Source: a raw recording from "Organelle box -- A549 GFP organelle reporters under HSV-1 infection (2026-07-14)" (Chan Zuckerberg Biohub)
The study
Live A549 human lung adenocarcinoma cells, each well carrying one GFP-tagged organelle marker (six in the set), are left uninfected or given mCherry-tagged herpes simplex virus 1 (HSV-1) at MOI 3 and filmed on a spinning-disk confocal.

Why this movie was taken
It is one of 32 infected fields (wells C4, D4) with the MAP1LC3B marker; 18 uninfected fields (A4, B4) are the controls. The collection records organelle reporters, cell shape and nuclei with and without virus. Nobody chose this field for what it shows, and it may be uneventful. Four panels show one field: top left, GFP-MAP1LC3B (autophagosome marker), a maximum projection that may not span the whole cell depth; top right, label-free phase reconstructed from brightfield, one plane; bottom left, virus mCherry, which fills infected cells, one plane; bottom right, Hoechst (DNA), one plane. Six frames, at 0, 3, 6, 9, 12 and 15 h after virus addition; 0.351 µm per pixel. Cells can move, divide or detach unseen between frames. Fluorescence is shown at gamma 0.7 with fixed contrast; the brightest parts can saturate. Bleaching, drift and focus are uncorrected. Fields of one well may overlap and are not independent replicates.

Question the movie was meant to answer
Do the GFP-MAP1LC3B signal, cell shape, nuclear DNA stain and viral mCherry change over 15 h after virus addition, and if so, when and in which cells?

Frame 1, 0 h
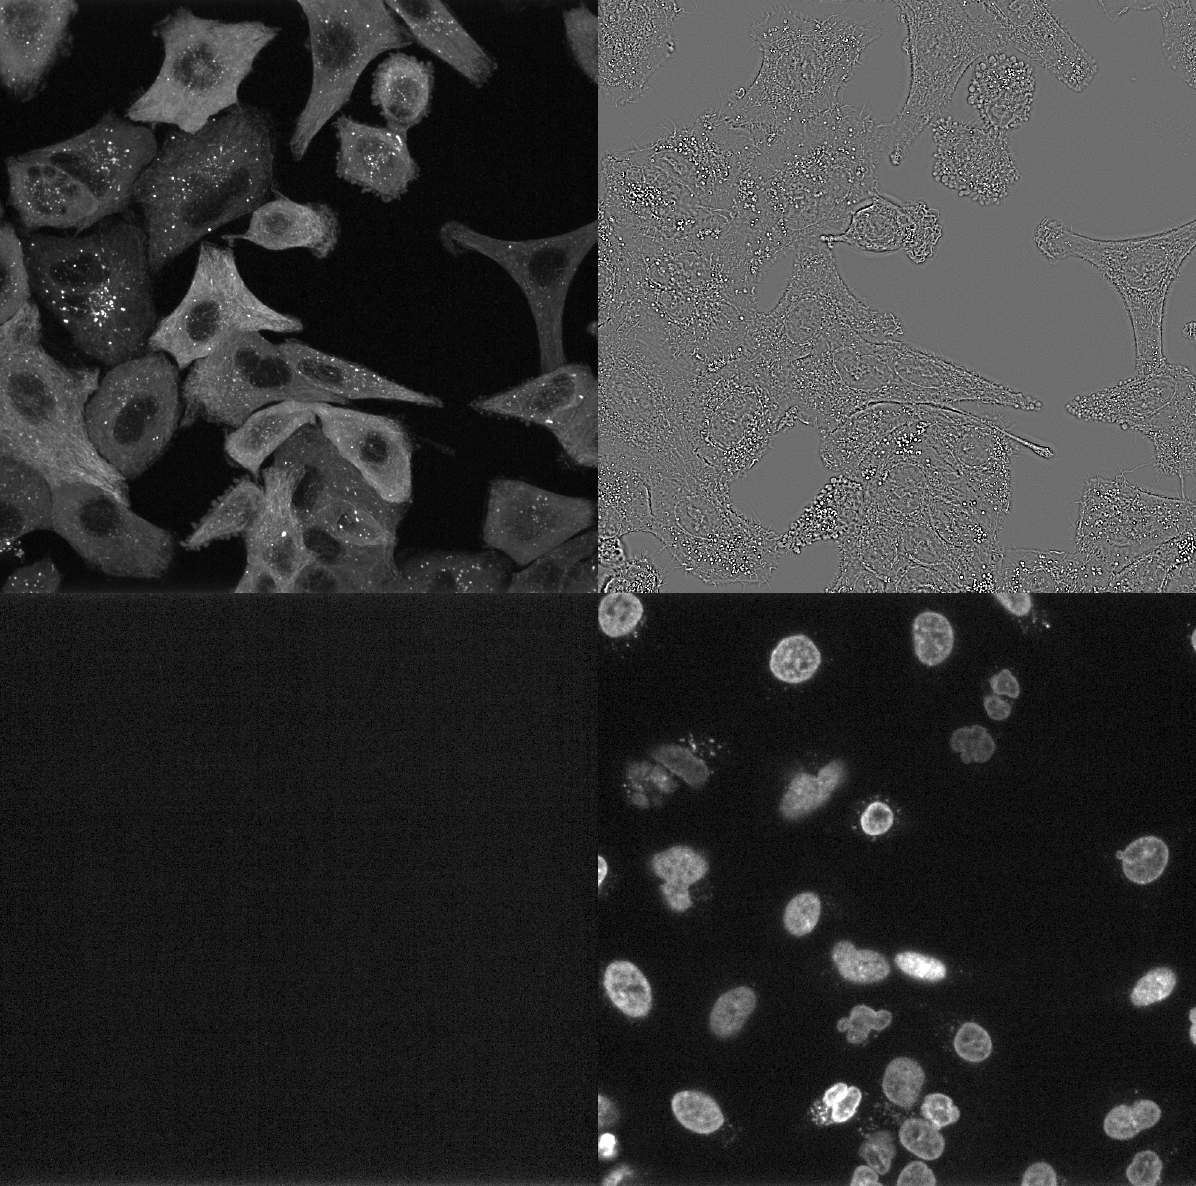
These A549 lung carcinoma cells carry GFP-MAP1LC3B, a reporter of autophagy. LC3B is normally spread through the cytosol; when autophagy is induced it is lipidated and attached to autophagosome membranes, appearing as puncta until lysosomes degrade it. More puncta can therefore mean faster formation or slower clearance. HSV-1 enters, delivers its DNA to the nucleus and builds replication compartments there. Its ICP34.5 protein blocks autophagosome formation in neurons and fibroblasts by binding Beclin 1, but this depends on cell type and is absent in corneal epithelial cells [PMC9655901], so the outcome in A549 cells cannot be assumed. The experiment asks whether LC3B, cell shape and DNA change as viral mCherry appears.

At 0 h no cell shows mCherry above background, as expected before viral genes are expressed, so this frame serves as the baseline. That baseline is uneven. Most cells are spread, with diffuse LC3B that is weaker over the nucleus, but a few hold many bright puncta, one clustered beside its nucleus, where autophagosomes and lysosomes often gather. In several brighter cells LC3B looks fibrous, perhaps following microtubules.

Some cells are already abnormal: a few are contracted and covered in blebs, and several nuclei are lobed or fragmented, one into several small bodies that exclude LC3B. One contracted cell already has Hoechst brightest at its small nucleus's edge, so a chromatin rim alone does not prove viral replication. These features probably reflect prior stress or faulty division, and cannot later be credited to the virus.

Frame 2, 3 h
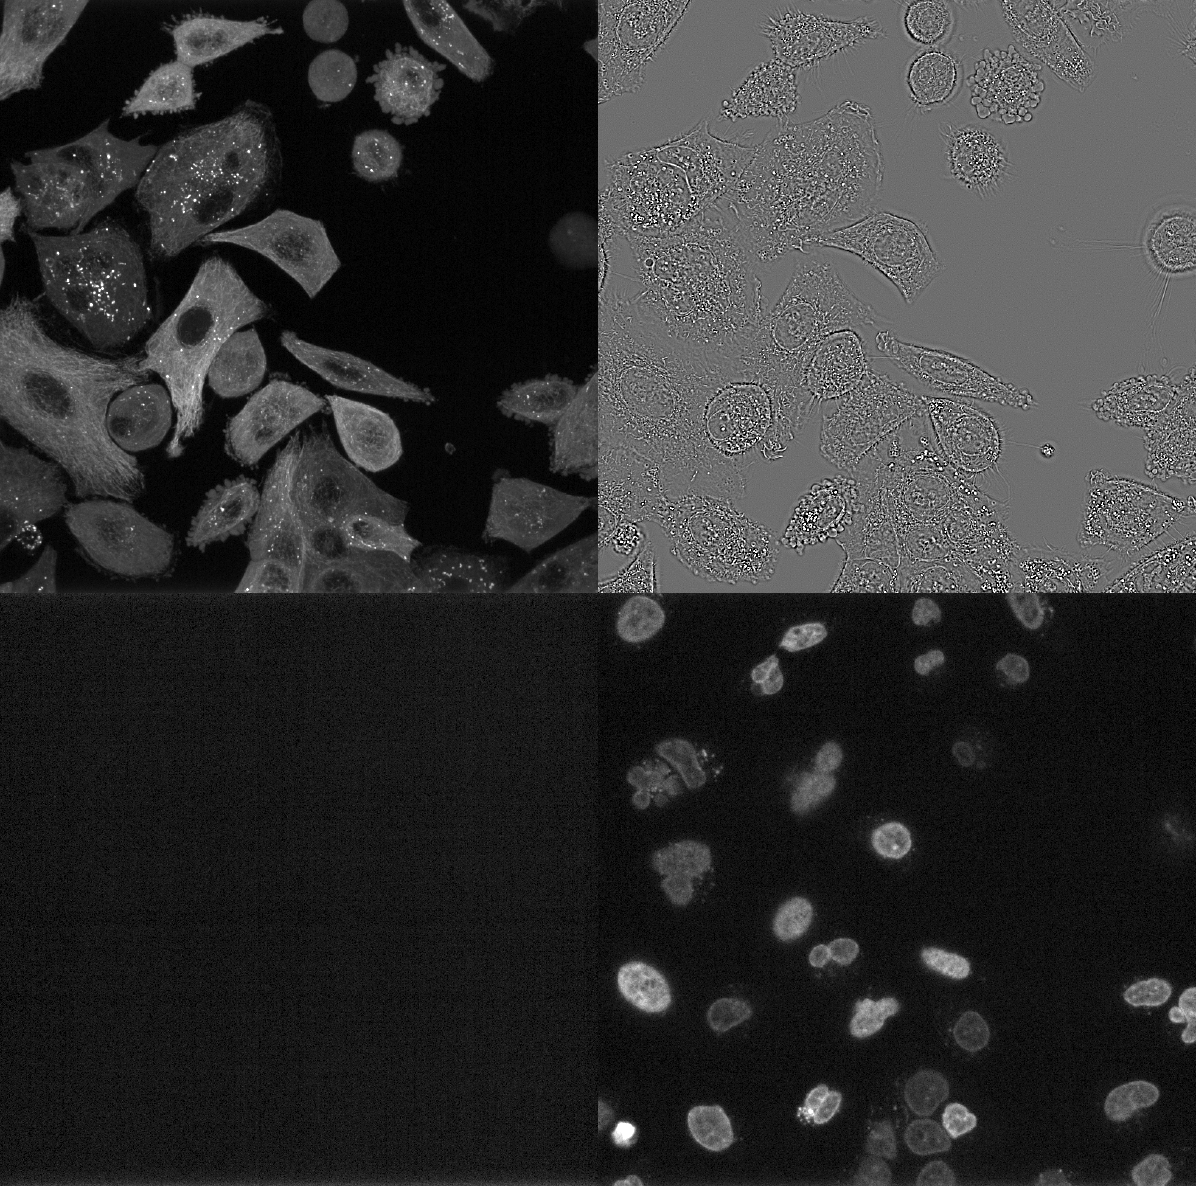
Cells are pulling in before viral mCherry rises above background. Together they cover about 51% of the field, down from 60%, whereas cells in two uninfected fields spread further over the same 3 h. The contraction therefore probably comes from exposure to virus rather than from imaging. HSV-1 can enter and express its first genes by 3 h, before a reporter has accumulated.

Several previously spread cells have rounded, including the branched cell near the right edge, now a ball with retraction fibres. Its Hoechst is faint, which fits a nucleus lifted out of the focal plane better than mitosis, whose condensed chromosomes should be bright. Early viral loss of adhesion is a likely cause.

Two spread cells near the upper edge appear replaced by pairs of smaller cells, suggesting division. In one pair the nuclei taper toward each other and one is multilobed, as after faulty chromosome segregation, though migration during the gap could mislead.

One contracted, blebbed cell has respread and its nucleus enlarged, so its earlier contraction was reversible.

LC3 changes unevenly: puncta increase in one large cell and disperse from beside the nucleus in its neighbour, while most rounded cells stay mainly diffuse. There is no field-wide autophagy response yet.

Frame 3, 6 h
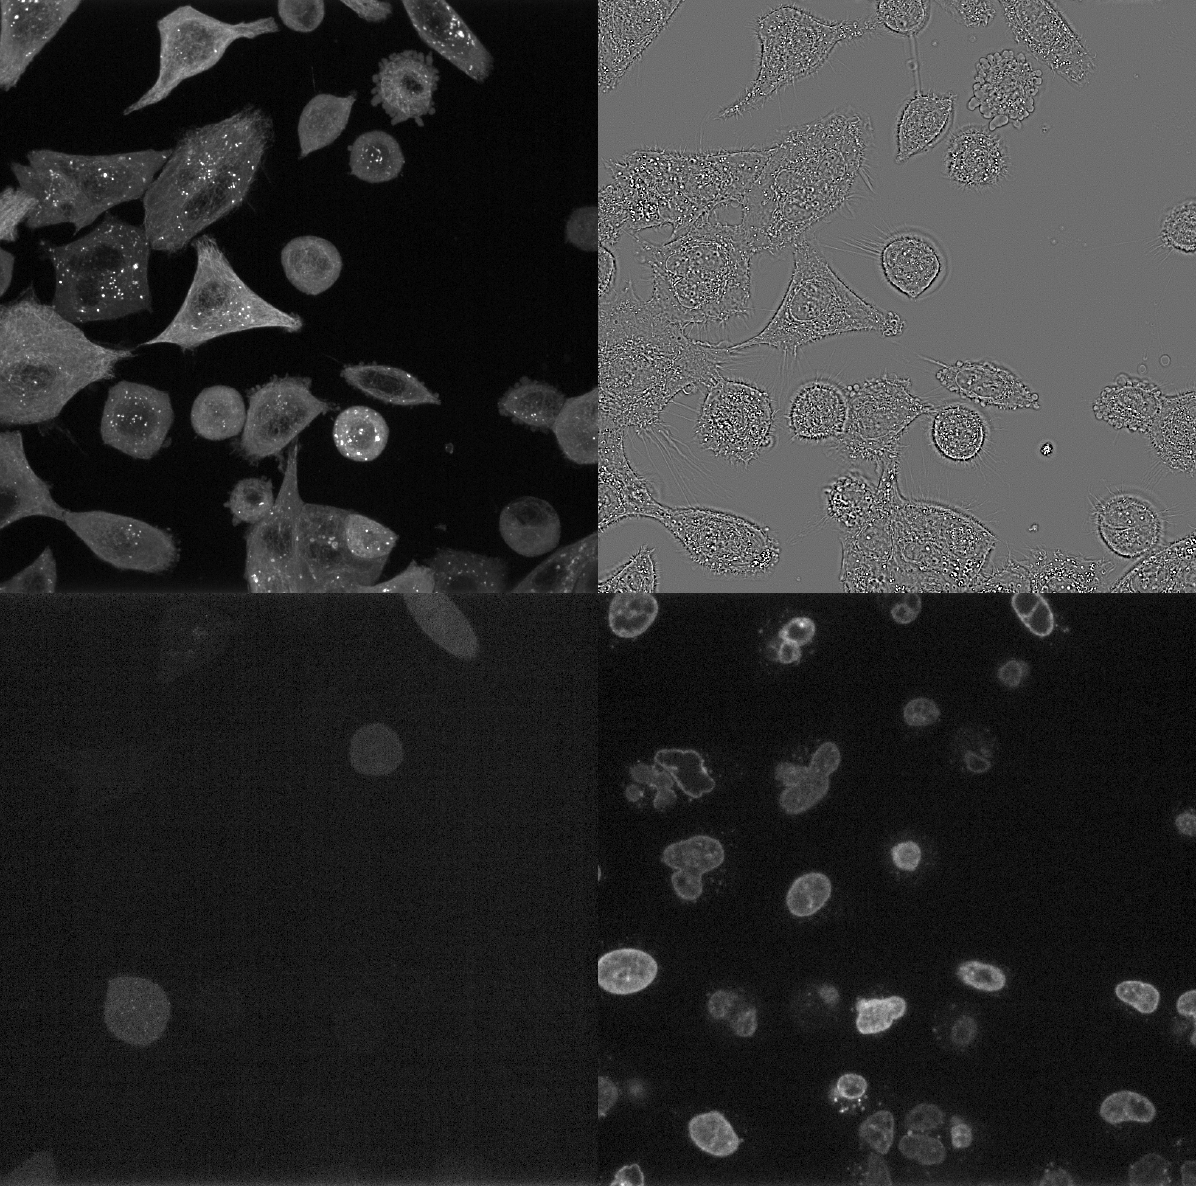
Viral gene expression is now detectable: mCherry has risen clearly in at least four cells, an elongated cell at the upper edge, a small round one, a polygonal one and one in the lower left corner, with fainter signal in a few others. The spread suggests infections advancing at different rates, and dark cells may still be infected.

Contraction runs ahead of the reporter. Cells now cover only about 40% of the field, down from 51%, and rounding occurs in dark cells, including the blebbed cell that had respread. Uninfected cells keep spreading over this interval, so loss of adhesion probably belongs to early infection.

Some nuclei have reorganised. In the elongated cell and in two spread cells with faint mCherry, Hoechst now lines the rim around a darker interior. HSV-1 replication compartments are known to push host chromatin outward [PMC6832731], so they probably do so here, although a change of focal plane could contribute.

LC3 does not simply follow mCherry. Puncta increase in the polygonal cell, but also in a triangular cell and a newly rounded one without clear mCherry, so stress or undetected infection are both possible.

One supposed daughter pair now appears as a single cell with two nuclear bodies, suggesting failed cytokinesis or fusion rather than completed division, unless one cell left.

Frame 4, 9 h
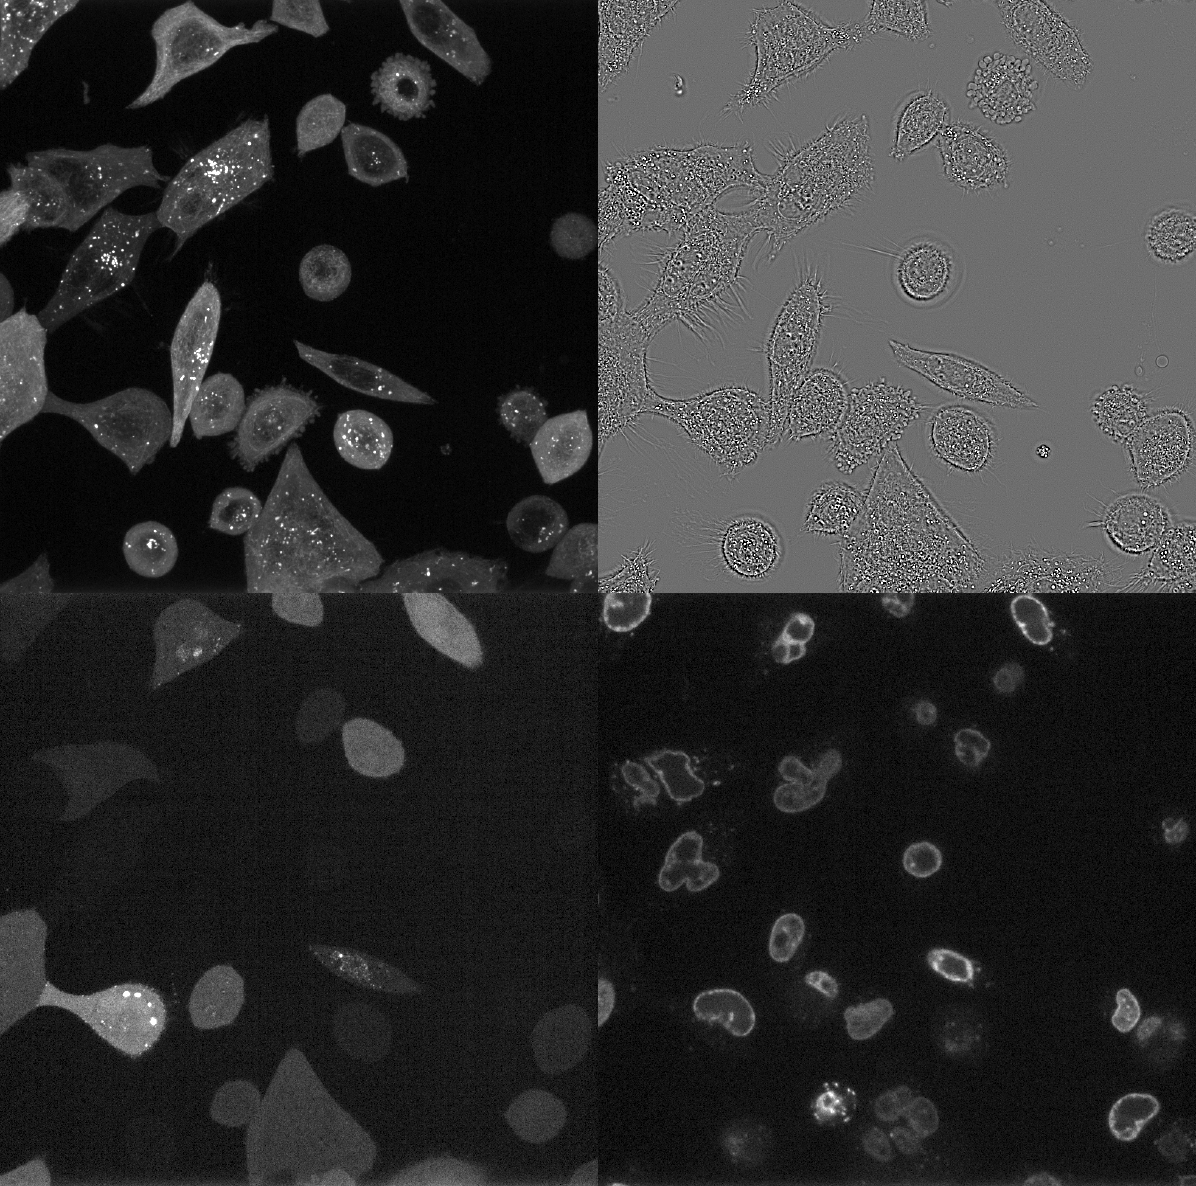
Viral gene expression has spread to roughly 18 of 29 cells, and the early positive cells have brightened, as expected if infections that began at different times are now advancing. The polygonal cell is brightest, and its largest mCherry bodies lie inside the nucleus, against the inner face of the chromatin rim. They are therefore probably nuclear assemblies or aggregates of the viral reporter, not lysosomes.

Many more nuclei show Hoechst confined to a rim. The polygonal cell's nucleus has enlarged and hollowed, probably as viral replication compartments displace chromatin. A round cell with barely detectable mCherry has a clear rim, and the dark former triangular cell's nucleus is starting to clear, so remodelling can at least keep pace with the reporter.

Near the lower edge, three cells with visible borders at 6 h now look like one, with even LC3 and mCherry and about five nuclei drawn together. They have probably fused. HSV-1 fusion proteins can do this, most strongly in syncytial mutants [PMC8472851], although a cell leaving unseen is possible.

LC3 puncta are strongest in weakly labelled or dark cells: two spread neighbours have gathered them into clusters, and the now spindle-shaped triangular cell keeps many, some brighter. The polygonal cell has lost about half of its brighter puncta. That fits a late viral block on autophagy, but faster clearance would look the same.

Rounding remains reversible: the small mCherry-positive round cell has respread.

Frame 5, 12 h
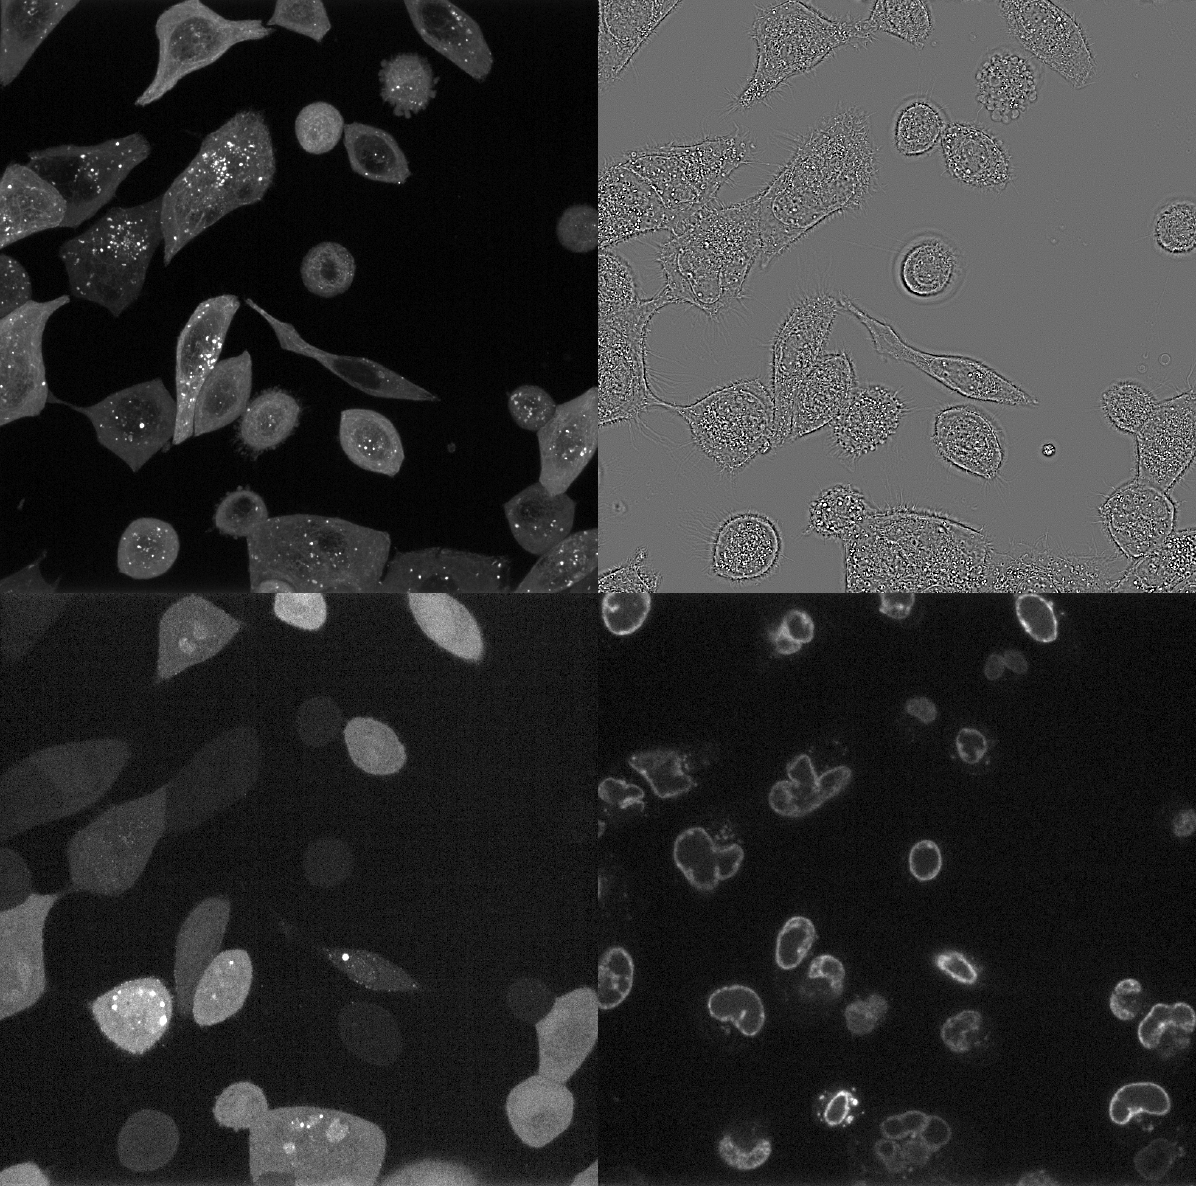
Infection is advancing across the field: about 25 of 29 cells now show at least faint mCherry, including several that were dark or barely labelled at 9 h. Among these are the spindle-shaped former triangular cell, whose nucleus had begun to clear, and the round cell whose chromatin was already at the rim. Nuclear remodelling, probably by viral replication, can therefore start about when the reporter becomes detectable or slightly before.

The spindle cell's nucleus has enlarged and hollowed, as has the lobed nucleus of one newly positive spread cell. In the upper-edge cell with two nuclear bodies and in several nuclei of the multinucleate lower-edge cell, mCherry is concentrated inside the chromatin outline. The polygonal cell's bright bodies also lie just inside its nuclear margin. Viral reporter is thus gathering in nuclei, where HSV-1 replicates and assembles capsids, though its protein identity is unknown.

LC3 puncta remain abundant in the spread neighbours and spindle cell as mCherry rises, so detectable viral expression does not quickly abolish them. A late block remains possible, but puncta number cannot separate formation from clearance.

Overall cell coverage is steady at about 35% of the field, so the earlier contraction has stopped. Adhesion changes in both directions: the multinucleate cell's pointed end has retracted, while some rounded cells respread.

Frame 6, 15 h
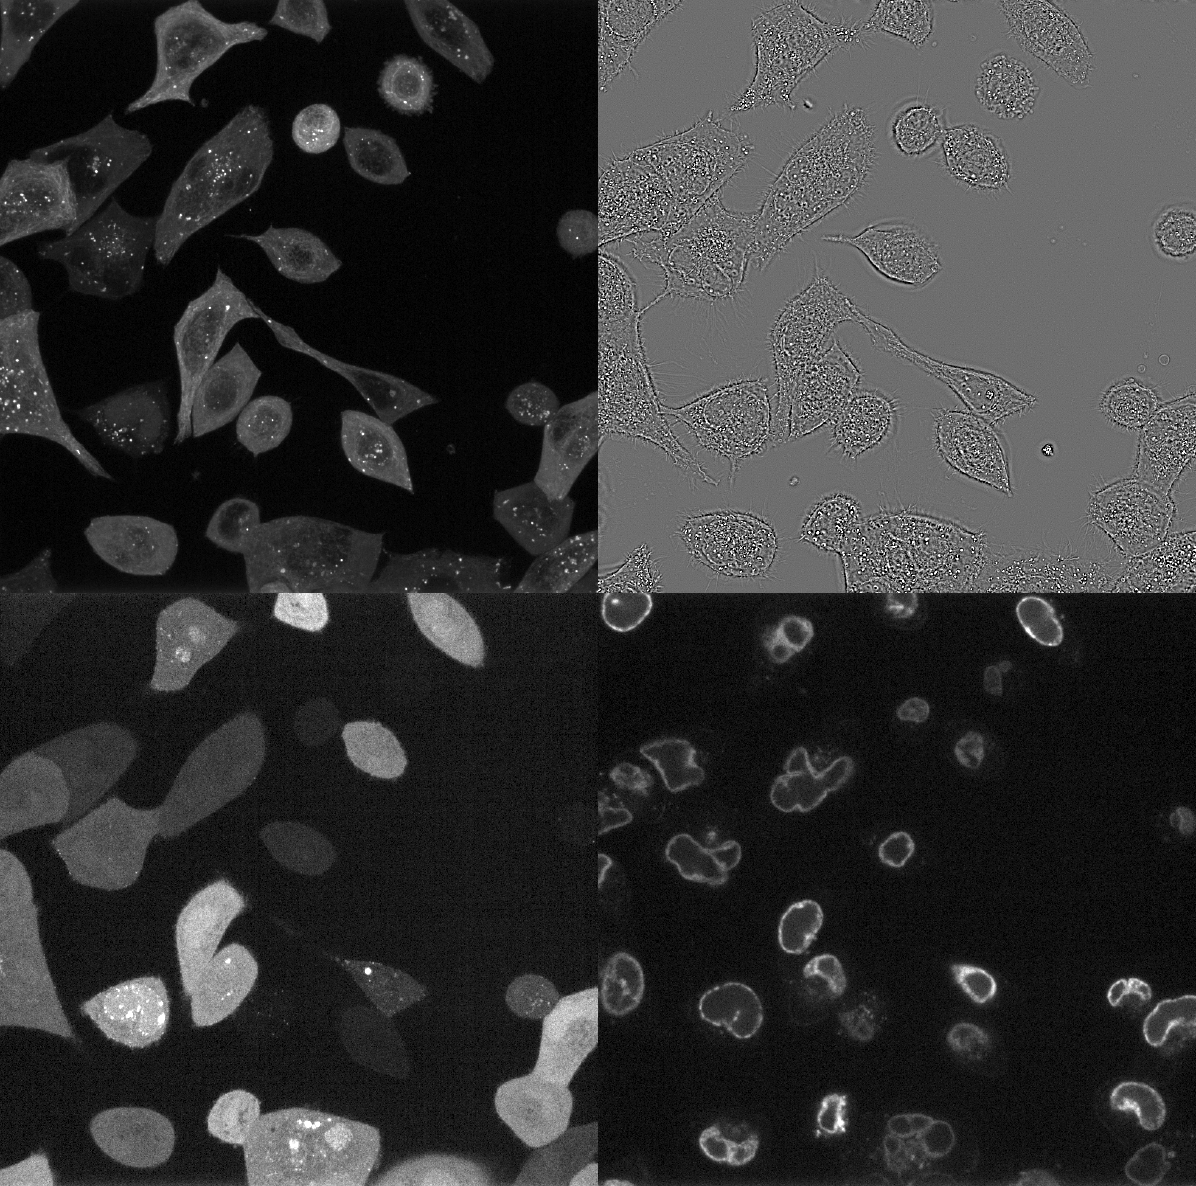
Viral protein still accumulates in many cells, but not all: several faint cells have kept nearly constant mCherry since 9 h, as if their infections had stalled. LC3 does not follow one course. In the spindle cell, mCherry has risen sharply to about its neighbour's level and most bright LC3 puncta have gone, while the two spread neighbours, whose mCherry rose less, keep many dimmer puncta. This resembles a late viral block on autophagosome formation. Yet the strongly positive cell at the left edge has gained puncta, and small ones have returned in the polygonal cell. Infection level alone therefore does not set puncta number; slowed clearance could explain the gains.

Diffuse LC3 is more consistent. Since 9 h it has fallen by roughly 40% in strongly positive cells but about 10% in weak or dark ones, similar to uninfected fields, so bleaching alone does not explain it. Viral shutoff of host protein synthesis is probable, though thinning of respread cells would add to the loss.

In the polygonal and lower-edge cells mCherry bodies have multiplied inside the nuclei, probably as viral assemblies or aggregates.

Two round cells have respread as their mCherry rose, the lower one showing rimmed nuclear lobes. The blebbed cell has smoothed but stays essentially dark. Infected cells remain attached and keep their mCherry, so there is no clear lysis by 15 h.

